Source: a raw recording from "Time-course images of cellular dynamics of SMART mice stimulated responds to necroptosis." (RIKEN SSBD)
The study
Primary peritoneal macrophages and embryonic fibroblasts from transgenic mice expressing SMART, an ECFP/Ypet FRET sensor built on an MLKL fragment, were imaged untreated or under cell-death stimuli, some with a RIPK3 inhibitor or on Ripk3 or Mlkl knockout backgrounds, to follow RIPK3-MLKL activation in living cells.

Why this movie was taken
It is one of a set comparing stimuli and genotypes. Wild-type macrophages were primed for 4 h with 10 ng/mL LPS, then given 125 nM 5z-7-oxozeaenol (TAK1 inhibitor) without the caspase inhibitor zVAD; a companion condition adds zVAD. Left, grey: summed CFP + FRET fluorescence. Right: same field, hue is FRET/CFP ratio relative to the first two frames (blue 0.8 or less, cyan 0.95, green 1.1, yellow 1.25, red 1.4 or more); a higher ratio reports RIPK3-MLKL activation. Too-dim pixels are grey; hue is unreliable in dim areas and at moving edges, and bleaching is uncorrected. Widefield, 60x oil, 37 C, small crop, 0.107 µm/pixel after 2x enlargement. 15 frames at a listed 5 min interval (0 to 70 min, unconfirmed), excerpted from 60 frames; the excerpt's start and the drug addition time are unknown.

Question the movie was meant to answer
Does the FRET/CFP ratio change in macrophages under this stimulus without zVAD, and how do the cells' shape and fluorescence behave meanwhile?

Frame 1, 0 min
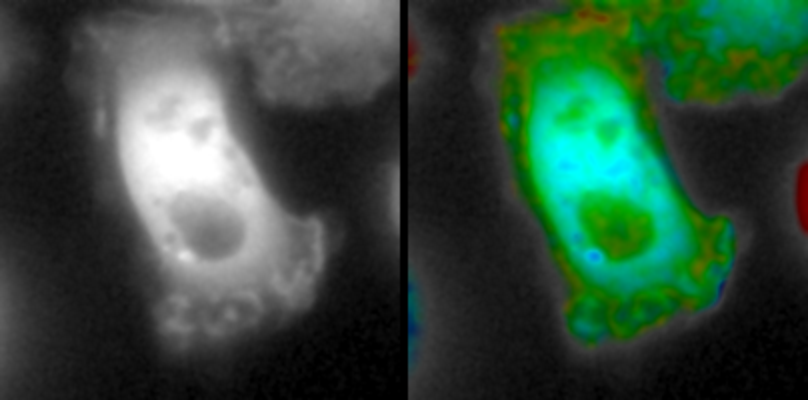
This macrophage carries SMART, a cytosolic sensor in which a fragment of MLKL links ECFP to Ypet, so a rise in FRET/CFP reports MLKL activation downstream of RIPK3. LPS signals through TLR4. TAK1 normally drives NF-κB survival signalling and, with its downstream kinases, restrains RIPK1. From other work, blocking TAK1 frees RIPK1 to assemble a death complex with FADD and caspase-8 (PMC11224406). Active caspase-8 holds back necroptosis, largely by cleaving RIPK1; its cleavage of RIPK3 appears dispensable for this brake (PMC11094093). It can also drive apoptosis or gasdermin-dependent lysis. With no zVAD here, the test is whether RIPK3-MLKL signalling still emerges, or whether the cell dies another way.

For now the cell is intact and attached. Its cytoplasm retains abundant sensor, which is largely kept out of the round nucleus and several vacuoles, probably endocytic compartments. The ruffled, folded margins of this cell and its neighbour suggest working actin and membrane, and neither cell shows large blebs or ballooning. The thick cell body sits near the baseline ratio, as expected because these first frames define the reference. The higher values over the thin margins and nucleus coincide with weak signal, so they are not evidence of local MLKL activation. Drug exposure may already have begun, but no death response is evident.

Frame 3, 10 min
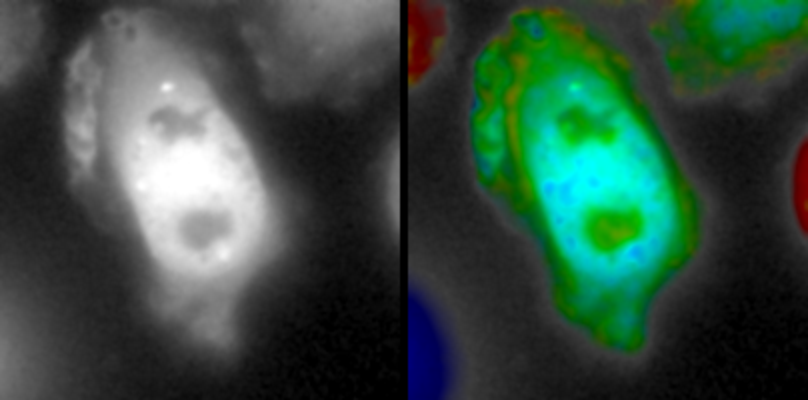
The macrophage is still alive and motile: it shifts its protrusive activity from one end to another, with no sign yet of dying. The ruffles at the nuclear end and flank shrink and that end narrows to a short tail, while a folded sheet builds up along the opposite flank by 10 min. Turnover this fast requires working actin and energy supply, probably Rac-driven branched actin at the new margin and myosin contraction at the tail. The vacuoles also change outline, as expected of active endocytic traffic, though fusion cannot be resolved.

The nucleus looks smaller and less round at 10 min, but turning of the cell or a focus shift could explain this, so it does not establish apoptotic condensation.

The thick cytoplasm stays near its baseline ratio and keeps its sensor, so SMART reports no RIPK3-MLKL activation and the membrane shows no gross leak. The extreme ratios in dim cells at the edges are not interpretable as responses.

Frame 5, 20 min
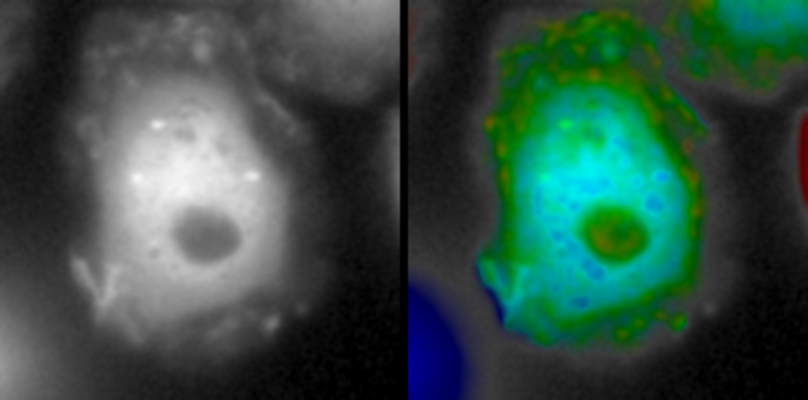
The macrophage spreads and flattens, the opposite of the rounding and shrinkage expected of a dying cell. By 15 min the narrow tail has broadened and a straight, ridge-like ruffle stands along the flank near the nucleus. By 20 min that ruffle has collapsed into a short V-shaped fold, while thin, ruffled lamella surrounds most of the cell. Branched actin is probably pushing out around much of the margin as new adhesions hold it down, so the cell loses its elongated polarity.

The nucleus is again large, smooth and oval, so its smaller outline at 10 min was reversible and not apoptotic condensation. The vacuole cluster at the far end persists at 15 min but mostly disappears by 20 min, through shrinkage, membrane traffic or movement out of focus.

The cell body dims, probably because it is thinner, with some bleaching possible; a sharp loss of sensor, as in lysis, is not seen. Its ratio stays near baseline, so SMART still reports no RIPK3-MLKL activation.

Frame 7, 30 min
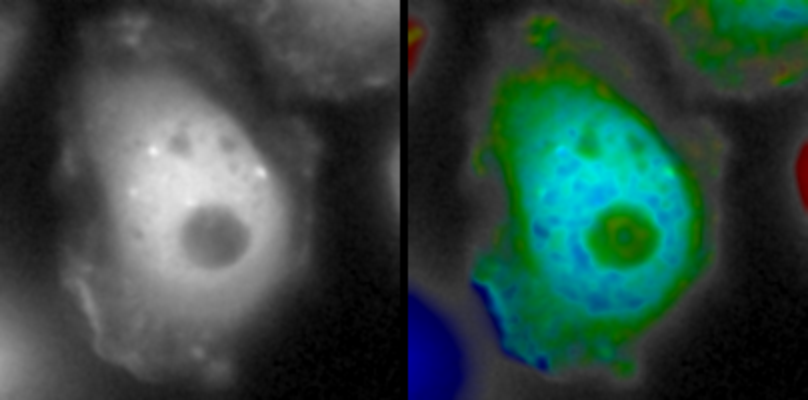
The macrophage keeps relocating its protrusions every few minutes, so its cytoskeleton and energy supply still work well into the recording. By 25 min the V-shaped ruffle is gone and the nuclear end has narrowed, while a smooth, fan-shaped lamella pushes out beside the nucleus. By 30 min that fan has flattened into a thin fringe, and a broad sheet edged by a ridge-like ruffle has grown on the opposite flank. Patches of Rac-driven actin assembly are probably competing, with none yet fixing a lasting front.

Vacuoles return at the end away from the nucleus, one distinct at 25 min and at least two at 30 min. This fits ongoing endocytic traffic or movement through focus rather than permanent loss. The nucleus becomes rounder without shrinking or fragmenting, again arguing against apoptotic condensation.

The cell body retains its sensor and stays near baseline, with slightly lower-ratio mottling, so SMART shows no RIPK3-MLKL activation. The very low ratio along the new ruffle is probably a motion artefact.

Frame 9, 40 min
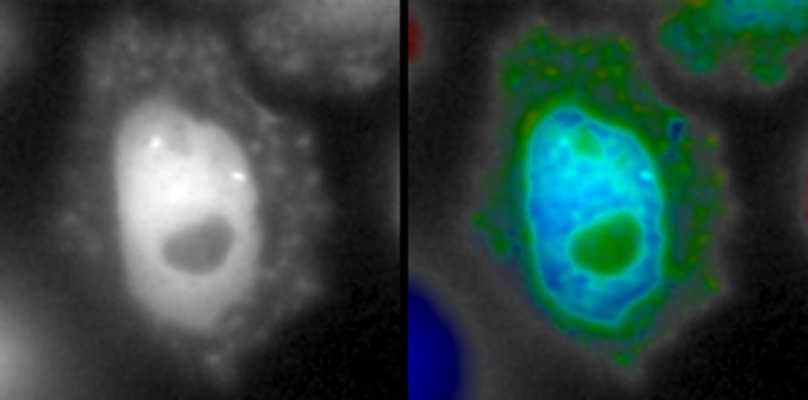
The macrophage shifts from roaming protrusions to pulling its cell body together, the first change that could be an early death response. At 35 min the thick body is already more compact, but a ruffle still stands along one flank. By 40 min that ruffle is gone, and a sharply bounded oval body sits within a broad, thin, granular skirt. The skirt stays spread, so the cell has not detached. Actomyosin contraction probably draws cytoplasm inward and thickens the body, which would explain its brightness. Caspase-cleaved ROCK1 could drive this, but ordinary contraction remains possible.

The nucleus changes from round to indented, probably squeezed by the contracting cytoplasm; it is not fragmented. It still excludes the sensor, so its envelope remains a barrier, and the bright body argues against gross membrane leakage.

The body's ratio is now about 6% below its starting value, the latest point of a slow decline that began with the recording rather than with this contraction. Its direction is opposite to the rise expected from RIPK3-MLKL activation. A macrophage given zVAD as well shows a similar slow decline while still intact, so bleaching or another shared drift is the likeliest cause, and the drop does not identify a death pathway.

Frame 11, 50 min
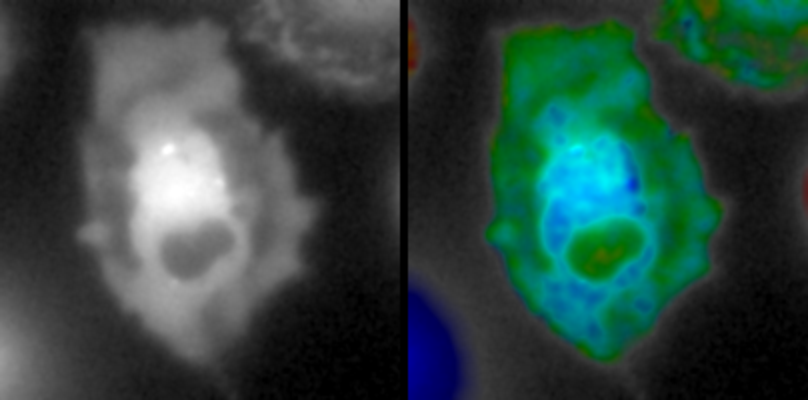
The macrophage now drives its cytoplasm out into the flattened margin while its thick core keeps shrinking, so this is a redistribution of the cell's contents and not a simple relaxation of the contraction at 40 min. At 45 min the oval body breaks its smooth outline and sends out short projections, while lumpy, sensor-filled folds appear throughout the skirt. These could be ruffles or small blebs. By 50 min they have mostly merged into a smoother, brighter lamella with a few small edge protrusions. The brightest cytoplasm covers about half the area it did at 40 min, yet the cell's total sensor is unchanged, so cytosol has moved rather than leaked. Continued contraction of the core could squeeze fluid into the margin, or actin could be rebuilding the lamella as contractility eases; the movie does not separate recovery from an early death change.

A thick core remains beside the nucleus, which becomes notched on the side facing it, perhaps pressed by the centrosome-Golgi region. The nucleus stays whole and still excludes most sensor, and the cell shows no gross leak.

The core's ratio dips to about 0.90 at 45 min and returns to about 0.93 at 50 min, while the refilled margin lies near baseline, so SMART still gives no convincing sign of RIPK3-MLKL activation. The neighbour's edge also becomes more folded.

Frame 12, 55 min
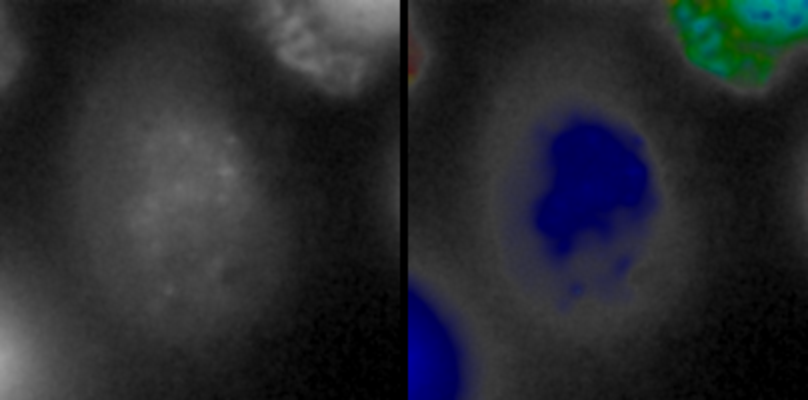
The macrophage has lysed: within one 5-min interval it loses roughly 70% of its signal, leaving a faint, blurred, rounded ghost with a few puncta. The neighbour stays bright and sharp, so lamp or focus failure is unlikely. Bleaching is too slow, and apoptotic shrinkage would concentrate the sensor rather than empty it. The sharp nuclear outline and lamella also vanish, though whether the nucleus itself broke down is not resolved.

In other macrophages with TAK1 blocked, caspase-8 drives gasdermin D cleavage, partly through caspase-1 (PMC11277400). Gasdermin pores followed by NINJ1-dependent rupture, which lets large proteins escape, are therefore a likely route here, but neither is visible. No ratio rise preceded the lysis, which argues against RIPK3-MLKL necroptosis. A macrophage given zVAD as well shows what that would look like at the same sampling: its ratio climbs from about 0.94 to 1.10 over 20 min before its sensor vanishes. A much faster rise inside one unsampled gap cannot be excluded, but would be unlike that cell. The remnant's very low ratio probably reflects residual autofluorescence.

The neighbour's margin has become lumpier, but it keeps its sensor.

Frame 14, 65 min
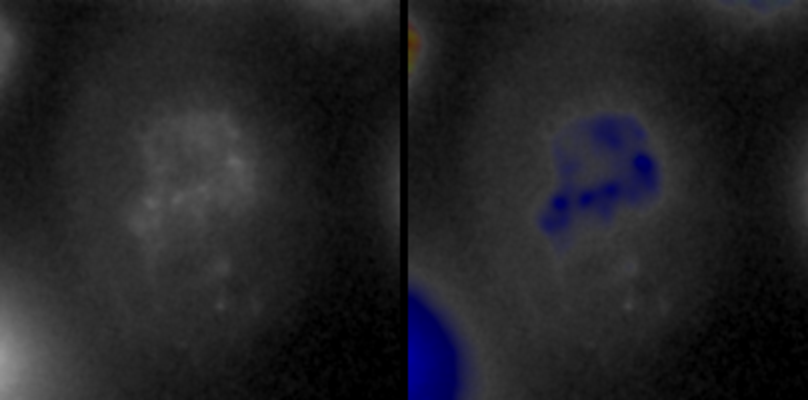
The lysed macrophage does not reseal or recover. Its remaining diffuse signal falls further by 60 min and then barely changes, so most of the soluble sensor probably escaped around 55 min, with a short tail afterward. What stays in place is a dim, irregular patch about 10 µm across with puncta in and along it. It lies over the former thick cytoplasm, about 9 µm from the nucleus's last clear position at 50 min, and is wider than that nucleus, so it is more likely collapsed perinuclear organelles and their autofluorescence than the nucleus itself. Where the nucleus lay is now dimmer, and without a DNA marker its fate cannot be read.

The neighbour now appears to follow. By 60 min it pulls back its lumpy margin into a bright, finely spiked edge, perhaps retraction fibres, and its ratio falls from near baseline to well below it. By 65 min only a faint haze, too dim for a reliable ratio, remains in view. This fits a second lysis, but withdrawal from the field could contribute because most of the cell lies outside it. Again, SMART shows no rise beforehand, which favours a RIPK3-MLKL-independent death, probably caspase-8-driven, though 5-min sampling could miss a brief rise.

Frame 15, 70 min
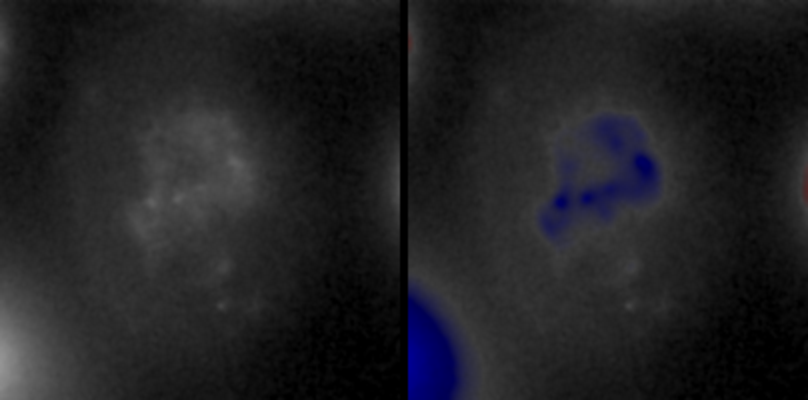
The lysed macrophage is now a stable corpse. Over this interval its remnant and puncta, lying over the former thick cytoplasm, hold their place and nearly all their brightness, so most soluble sensor has already escaped and what remains is probably trapped protein or organelle autofluorescence. Nothing rebuilds a lamella, and the remnant does not break into apoptotic bodies. Its very low ratio should not be read as MLKL inactivity, because little working sensor is left to report.

The neighbour's haze fades further, consistent with lysis or withdrawal from view. A blurred, bright, low-ratio body at another edge, present since 10 min, persists. It could be a rounded cell above focus, but its state is unresolved. The small high-ratio patches in dim edge cells shrink or appear without a coherent response, so they are not evidence of RIPK3-MLKL activation.

Overall, the central cell moved, gathered its cytoplasm into a compact body, pushed much of it back into the margin and then lysed abruptly without a detected SMART rise. This favours death independent of RIPK3-MLKL, probably caspase-8-driven and gasdermin-dependent, but this movie cannot identify the executioner.

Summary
TAK1 normally sustains survival signalling downstream of TLR4 and restrains RIPK1. In other LPS-stimulated or infected macrophages, blocking TAK1 lets RIPK1 and caspase-8 drive death, while active caspase-8 limits RIPK3-dependent necroptosis. SMART tests whether RIPK3-MLKL signalling still emerges.

From 0 to 30 min, the central macrophage repeatedly rebuilt ruffles and lamellae and kept a whole, sensor-excluding nucleus, so its cytoskeleton and membrane were working. By 40 min its cytoplasm had gathered into a compact body within a still-spread skirt, probably through actomyosin contraction. By 50 min the margin had refilled while the brightest core shrank to about half its area, with no loss of total sensor.

Between 50 and 55 min the cell lost roughly 70% of its signal, indicating lysis; more faded by 60 min and a stable remnant persisted to 70 min. A neighbour kept its sensor at 55 min, contracted its margin by 60 min and left only haze by 65 min, through lysis or withdrawal. The probable route is caspase-8 and gasdermin pores followed by membrane rupture, but none of these was imaged.

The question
The movie answers partly. The central cell's FRET/CFP ratio did not rise detectably before lysis; in the thick body it declined slowly from about 0.98 to 0.93 between 0 and 40 min, dipped to 0.90 at 45 min and was 0.93 at 50 min. Shape changed from motile and spread (0-30 min) to compact (40 min), then to a small core with a refilled margin (50 min). Fluorescence collapsed by 55 min, and the very low ratios afterward are not interpretable as MLKL inactivity.

The companion cell given zVAD behaves differently: after a similar slow decline its ratio rises from about 0.94 to 1.10 over 20 min (50 to 70 min of its own clip) as it rounds up, and then its sensor vanishes within 5 min. The sensor and sampling can therefore catch such a rise, and its absence here favours death without RIPK3-MLKL activation. However, this is one complete cell death against one companion cell, with uncorrected bleaching and unknown drug timing, so a much briefer or earlier rise remains possible. Without untreated and knockout comparisons, the pathway remains unproven.

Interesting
1. The cell compacted at 40 min, then moved cytosol into its margin while its core shrank further, just before lysis. This could be contraction squeezing fluid outward, sublytic gasdermin injury with membrane repair, or ordinary motility. Confidence in the shape change is high, in its cause low. Calcium and propidium iodide imaging with gasdermin D or ROCK inhibition would test it.

2. The thick cytoplasm's ratio fell slowly from the start. The zVAD cell fell by a similar amount before responding, so Ypet bleaching or another shared drift is likely; acidification or sensor cleavage could add to the dip at 45 min. Confidence is high that it fell, moderate that most of the fall is shared drift. Untreated controls, a pH reporter, an MLKL-mutant sensor and sensor immunoblotting would separate them.

3. The lasting remnant lies over the former thick cytoplasm, about 9 µm from the nucleus's last clear position at 50 min, and is wider than that nucleus. It is more likely collapsed organelles, unless rupture displaced and swelled the nucleus. Confidence in its identity is low. DNA, Golgi and lysosome markers, plus sensor-free cells to measure autofluorescence, would decide.

